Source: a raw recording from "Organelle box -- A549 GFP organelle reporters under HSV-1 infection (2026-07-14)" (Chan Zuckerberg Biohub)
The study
Live A549 human lung adenocarcinoma cells, each well carrying one GFP-tagged organelle marker, are filmed uninfected or with mCherry-tagged herpes simplex virus 1 (HSV-1) at MOI 3, on a spinning-disk confocal.

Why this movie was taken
It is one of 32 infected fields with this marker (wells C2, D2), alongside 18 uninfected fields (A2, B2); it was not chosen for what it shows. Four panels show one field: top left, GFP marker; top right, label-free phase, one plane; bottom left, viral mCherry, which fills infected cells, one plane; bottom right, Hoechst (DNA), one plane. The archive names the marker EDC4 (P-bodies), but this is doubtful: the pattern matches ATG101 (autophagosome formation sites) on its other plates, so two lines may have been swapped. Seven frames, at 0, 3, 6, 9, 12, 15 and 18 h after virus was added; 0.351 µm per pixel. GFP is a maximum projection that may not span the cells' whole depth. Fluorescence is shown with gamma 0.7 and fixed contrast; the brightest parts can saturate. There is no added correction for bleaching, drift or focus. Cells can move, divide or detach unseen between frames.

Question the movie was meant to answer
Do the GFP marker, cell shape, nuclei and viral mCherry signal change over 18 h after virus is added, and if so, when and in which cells?

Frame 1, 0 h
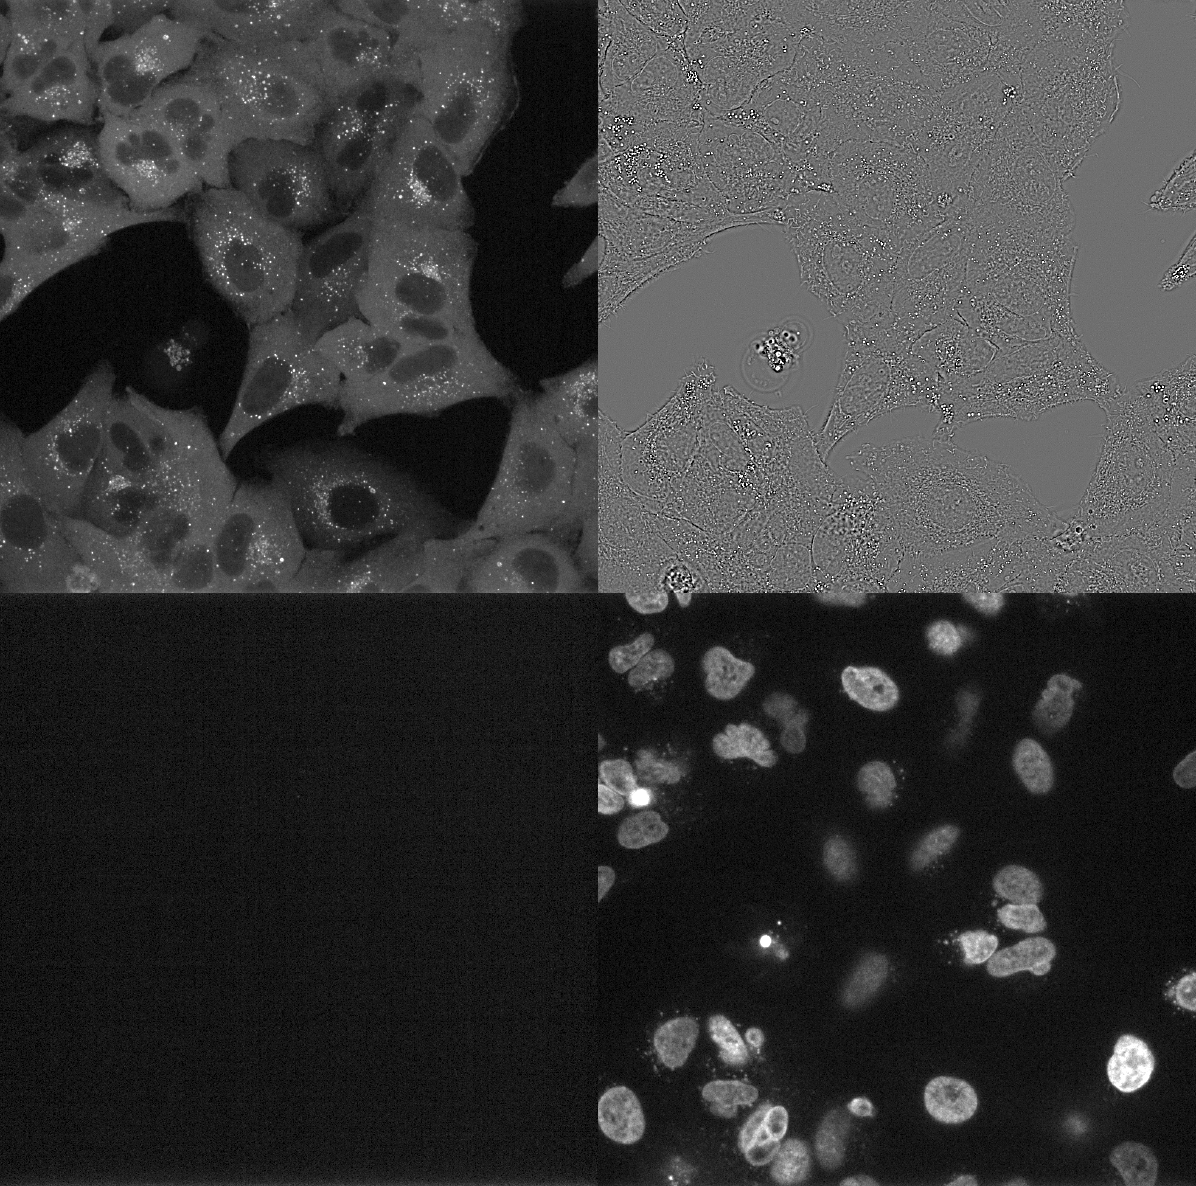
These A549 cells form a spread epithelial sheet with gaps, and they are about to meet HSV-1 at a dose that should let virus reach most of them. In other work, HSV-1 capsids travel along microtubules to the nucleus, where viral genes are expressed and DNA is replicated, while viral proteins degrade host mRNA and restrain autophagy. The tagged protein could report either of two systems: P-bodies, where untranslated mRNA and decay factors condense, or, if ATG101, sites where the ULK1 complex starts autophagosomes.

At 0 h the cells look uninfected. None shows mCherry above background, as expected before viral gene expression. The GFP protein is mostly soluble in the cytoplasm and largely excluded from nuclei, with many small puncta per cell, often crowded beside the nucleus. That abundance and clustering fit autophagy-related sites better than the fewer, scattered P-bodies typical of other cells, but some puncta could be autofluorescent lysosomes.

Most nuclei have smooth chromatin texture, though several are lobed or grouped within one cell, a baseline irregularity that predates infection. One rounded, granular cell in a gap has a compact, bright DNA remnant and is probably already dying, so it cannot be blamed on the virus.

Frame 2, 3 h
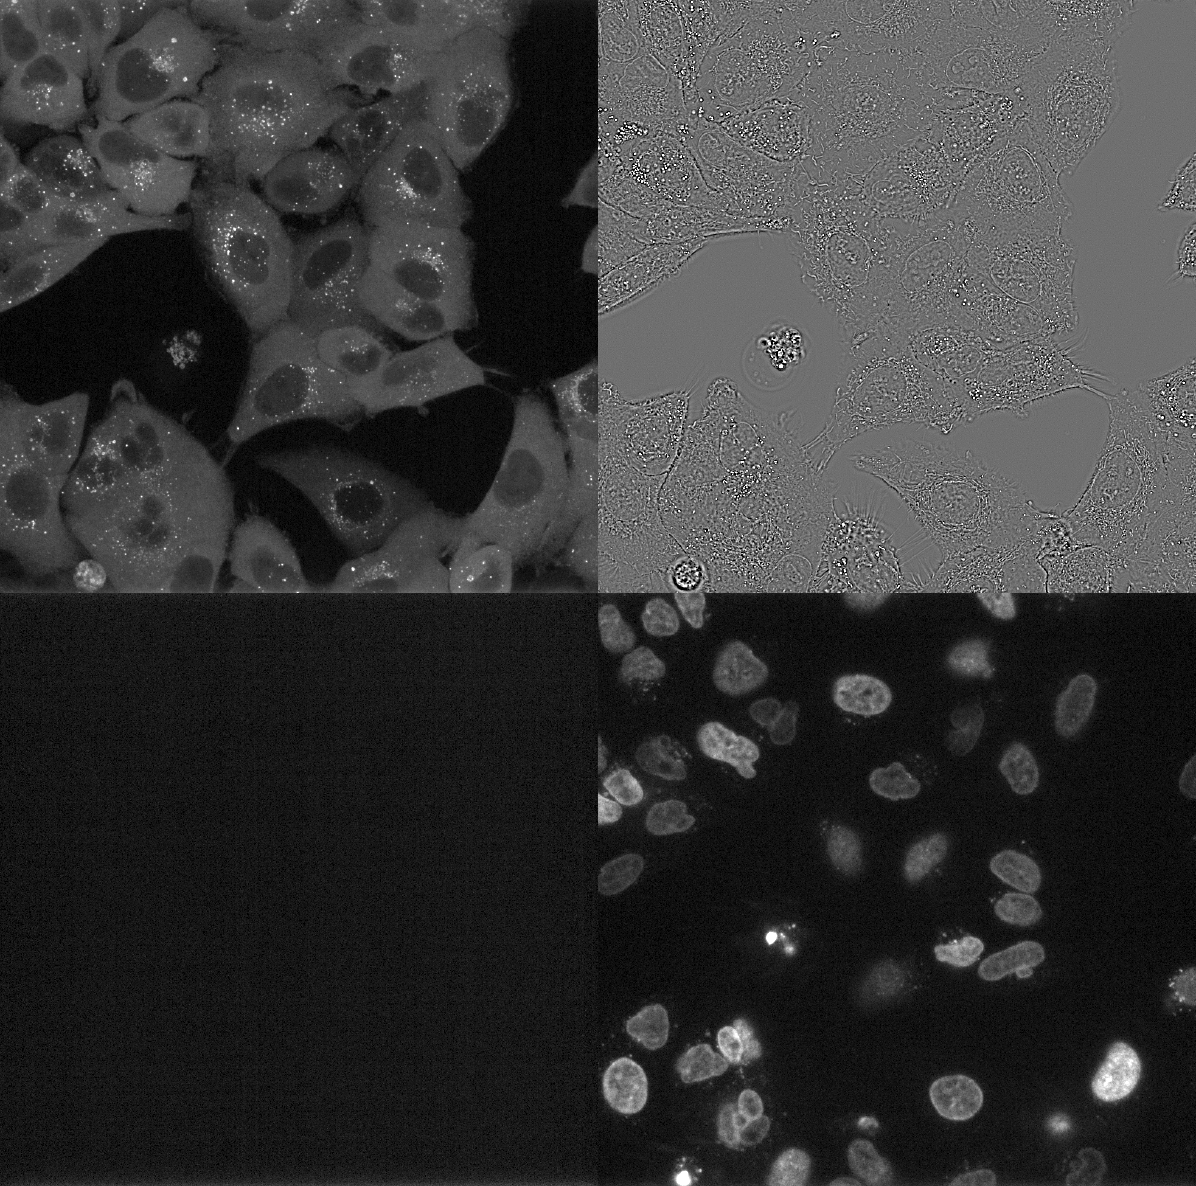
HSV-1 has produced no detectable mCherry in any cell by 3 h, so infection, if under way, is still at a stage this reporter cannot show. In other work, capsids have usually reached the nucleus by now and immediate-early genes are active, but the fluorescent product also needs time to accumulate and mature.

The GFP protein keeps its soluble cytoplasmic pool and clustered juxtanuclear puncta, with no field-wide gain or loss. Cells have mainly remodelled their edges: the flat cell in the lower gap has drawn in its broad lamella to a tapered tail, and neighbours have thin fibres at their margins, probably left by retraction. This fits ordinary A549 motility, though early viral signalling cannot be excluded.

Several nuclei show a clearer chromatin rim, but focus could explain it. The dying cell in the gap persists with fragmented DNA, and an already granular cell at the lower edge is now round with compact bright DNA, probably also dying from a cause predating viral expression.

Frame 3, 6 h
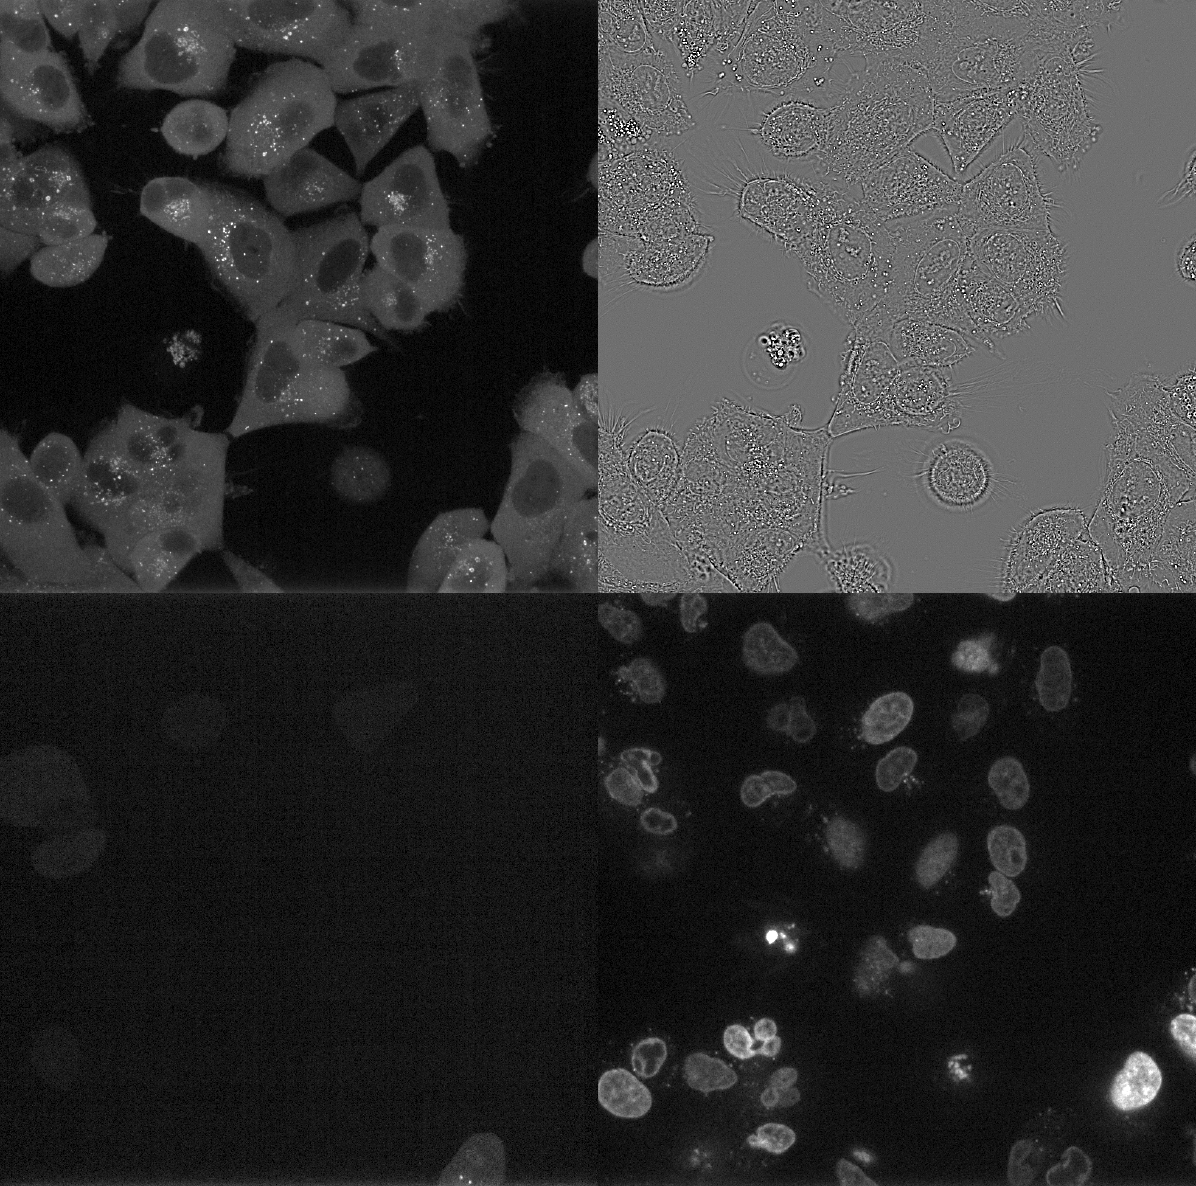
HSV-1 gene expression has become visible: faint mCherry now fills a few scattered cells, including a left-hand group, a rounded cell and an angular one in the upper sheet, one at the lower left and, brightest, one at the lower right edge. Most cells remain at background, so infection is advancing unevenly. In other work, single cells likewise differ in when HSV-1 expression starts and how fast it proceeds (PMC6570482).

Several mCherry-positive cells have nuclei with a DNA rim around a dim interior. In other work, viral replication compartments displace host chromatin this way, and chromatin withdraws gradually as they enlarge (PMC6832731).

Cells across the field have pulled in, from about 69% to 53% of the area, leaving retraction fibres. Two other infected fields shrink over the same 3 h, while three uninfected fields hold or spread, so ordinary motility is a poor explanation. Because mCherry-negative cells retract too, they are probably responding to virus exposure or to infection the reporter cannot yet show. The flat cell in the lower gap has probably rounded for mitosis, with clumped DNA and few GFP puncta, though death is possible. Elsewhere GFP puncta mostly persist, but the rounded mCherry-positive cell is mainly diffuse, with little nuclear exclusion.

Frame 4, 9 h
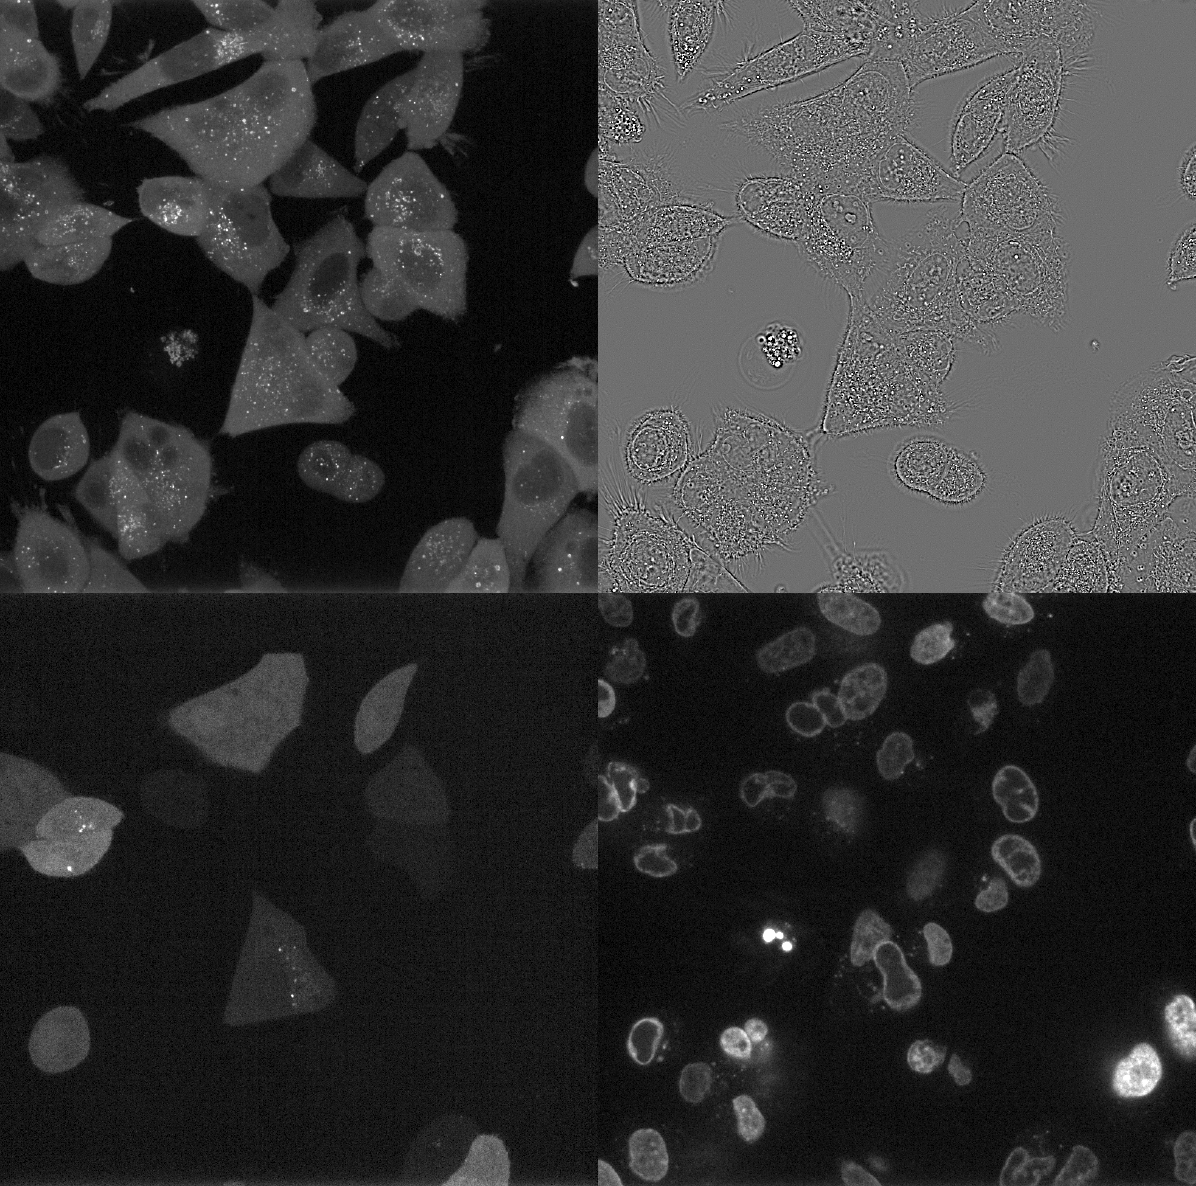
HSV-1 expression has risen steeply in the cells that were faint at 6 h, and new cells have joined: a central triangular cell, the right-hand pair and one at the lower edge are dimly mCherry-positive. Others remain negative, so onset is still staggered. Rimmed, dim-centred nuclei are clearer in many positive cells, consistent with growing viral replication compartments, and bright mCherry puncta already lie over nuclei of the triangular and left-hand cells.

In the upper sheet, the rounded positive cell and its larger negative neighbour have probably fused: one continuous mCherry-filled cell holds two rimmed small nuclei beside a larger, still-textured one, as if cells at different stages had merged. The triangular cell is probably a second fusion, since two cells lay here at 6 h and it now has one rimmed and one unrimmed nucleus in a nearly even mCherry cytoplasm. In other work, viral gB, gH/gL and gD can drive such fusion, though unseen overlap is possible. The lower-left positive cell has rounded away from its neighbours, and the angular one has narrowed to a spindle.

GFP puncta persist in infected cells but are scattered rather than juxtanuclear in both probable syncytia. The rounded cell in the lower gap has become a two-lobed, mCherry-negative doublet with two nuclei, supporting mitosis over death.

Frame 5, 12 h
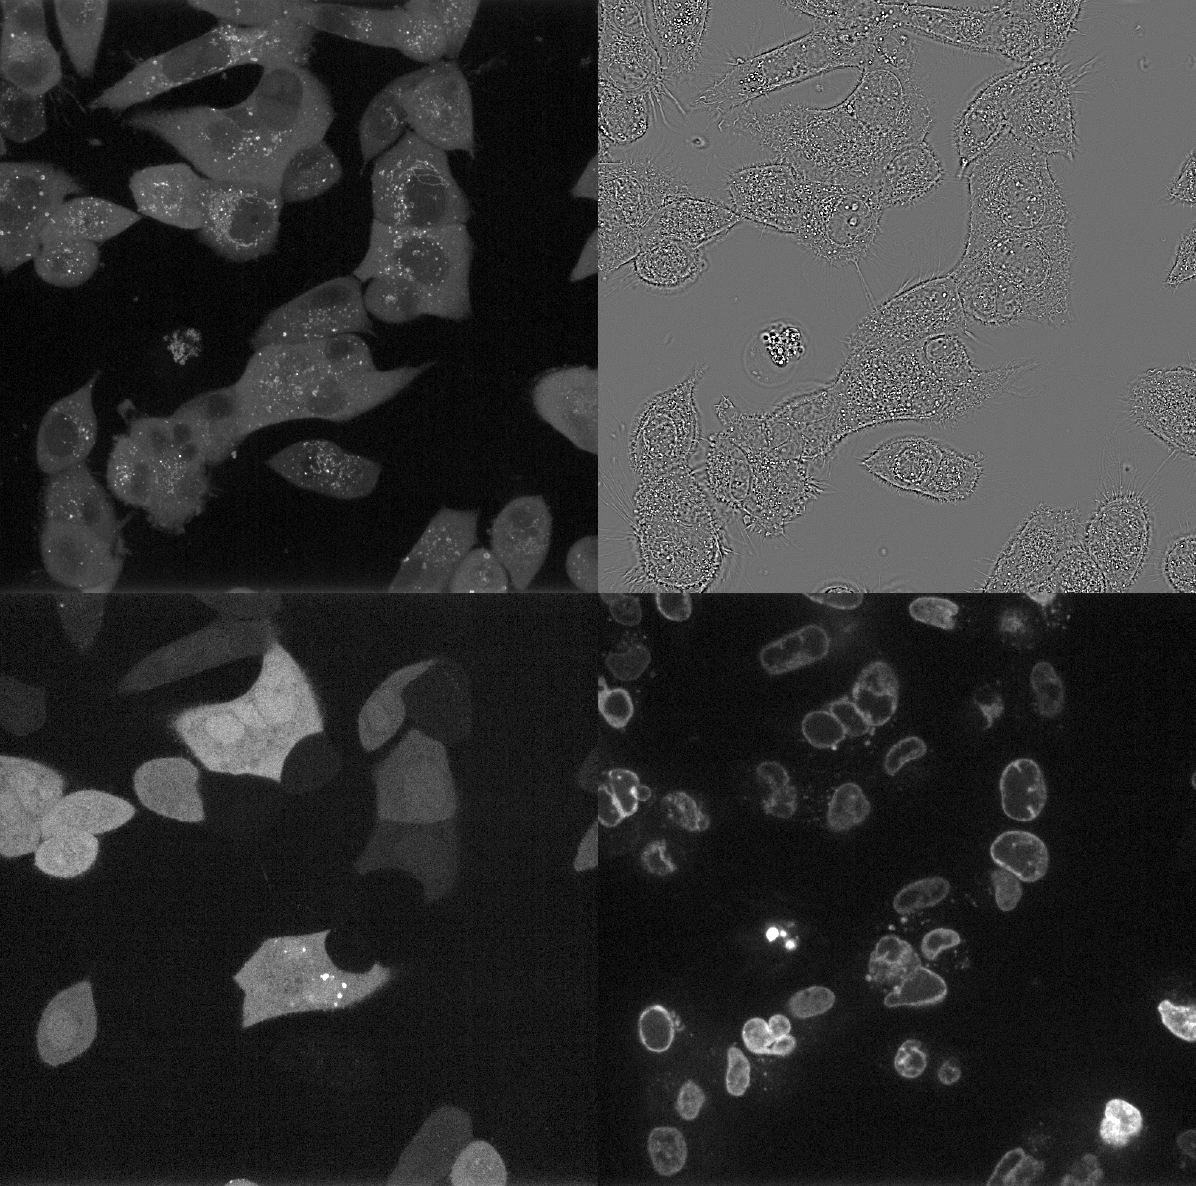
HSV-1 expression has spread to a little over half of the cell area, from about a third at 9 h: the triangular cell has gone from dim to among the brightest, and the cell left of the perinuclear-ringed one has climbed from barely detectable. The long cell above the syncytium and several of its neighbours are now faintly positive, and the doublet and the ringed cell have just crossed detection. They could be late starters or secondary infections; timing alone cannot separate these. The small cell notched into the triangular cell is still negative, so contact has not meant fusion there.

The upper syncytium keeps one continuous mCherry pool with brighter nuclei. In the triangular cell both nuclei now show altered, partly rimmed chromatin, and the right-hand pair's nuclei have thin DNA rims and emptier centres, consistent with expanding replication compartments.

GFP puncta respond cell by cell. The ringed cell has turned its cluster into a thread-like network around the nucleus, and one of the right-hand pair has similar looping threads, suggesting that the protein coats tubular or filamentous structures. The newly bright left cell has dispersed its dense cluster, and syncytial puncta have regrouped near the nuclei. The lower-left positive cell has re-elongated, making its rounding reversible, and the doublet has respread, arguing against death.

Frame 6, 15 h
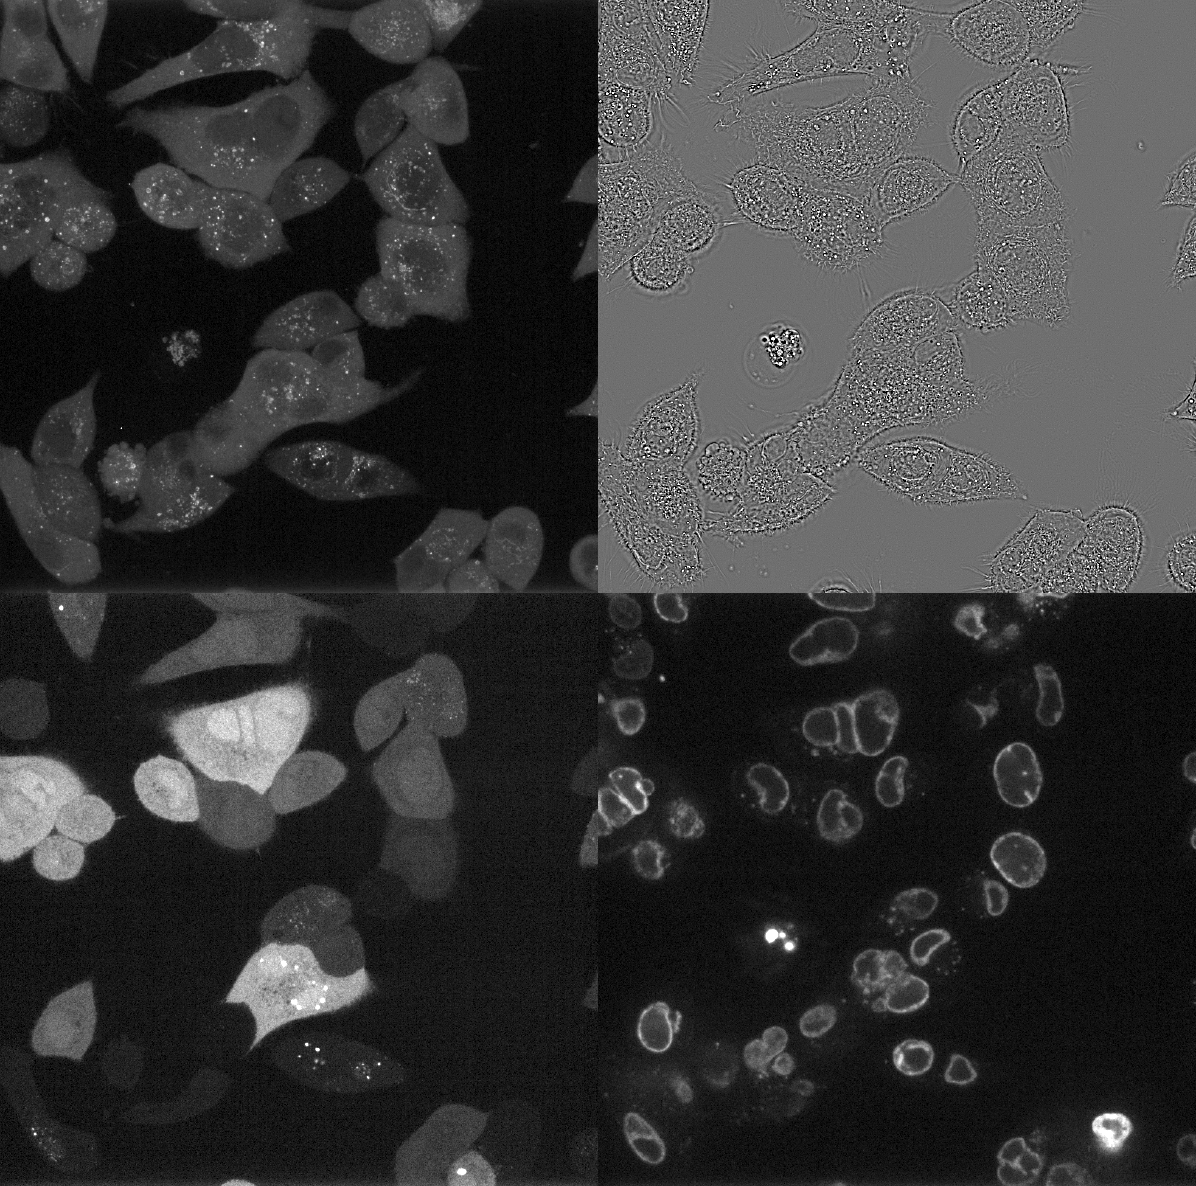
HSV-1 expression now occupies about four fifths of the cell area. The perinuclear-ringed cell has gone from barely detectable to clear mCherry, its small right-hand neighbour has risen further, the doublet has strengthened, and the notched cell and the cell above it are newly positive. Many late cells touch bright ones, which suits cell-to-cell spread, but slow first-round infection remains possible. Sharp mCherry steps at their borders argue against fusion there.

The doublet's nuclei now have DNA rims and dimmer interiors, consistent with early replication compartments. In the syncytium, the nuclei have pressed together and remain mCherry-bright.

Bright mCherry puncta, already in the triangular cell, now also mark the doublet and other weakly positive cells. Most of the strongest lie over nuclei, which suggests viral protein gathering in nuclear assemblies or aggregates. In other work, some fluorescent tags on the capsid protein VP26 cause such nuclear aggregates (PMC3432071), but the protein tagged here is unspecified, and lysosomes above or below the nucleus cannot be excluded.

The ringed cell has lost its thread-like GFP network as mCherry rose, leaving scattered puncta, whereas its left neighbour again has bright puncta, so its cluster's dispersal did not abolish them. A lower-left cell has rounded and blebbed, probably from stress or early death.

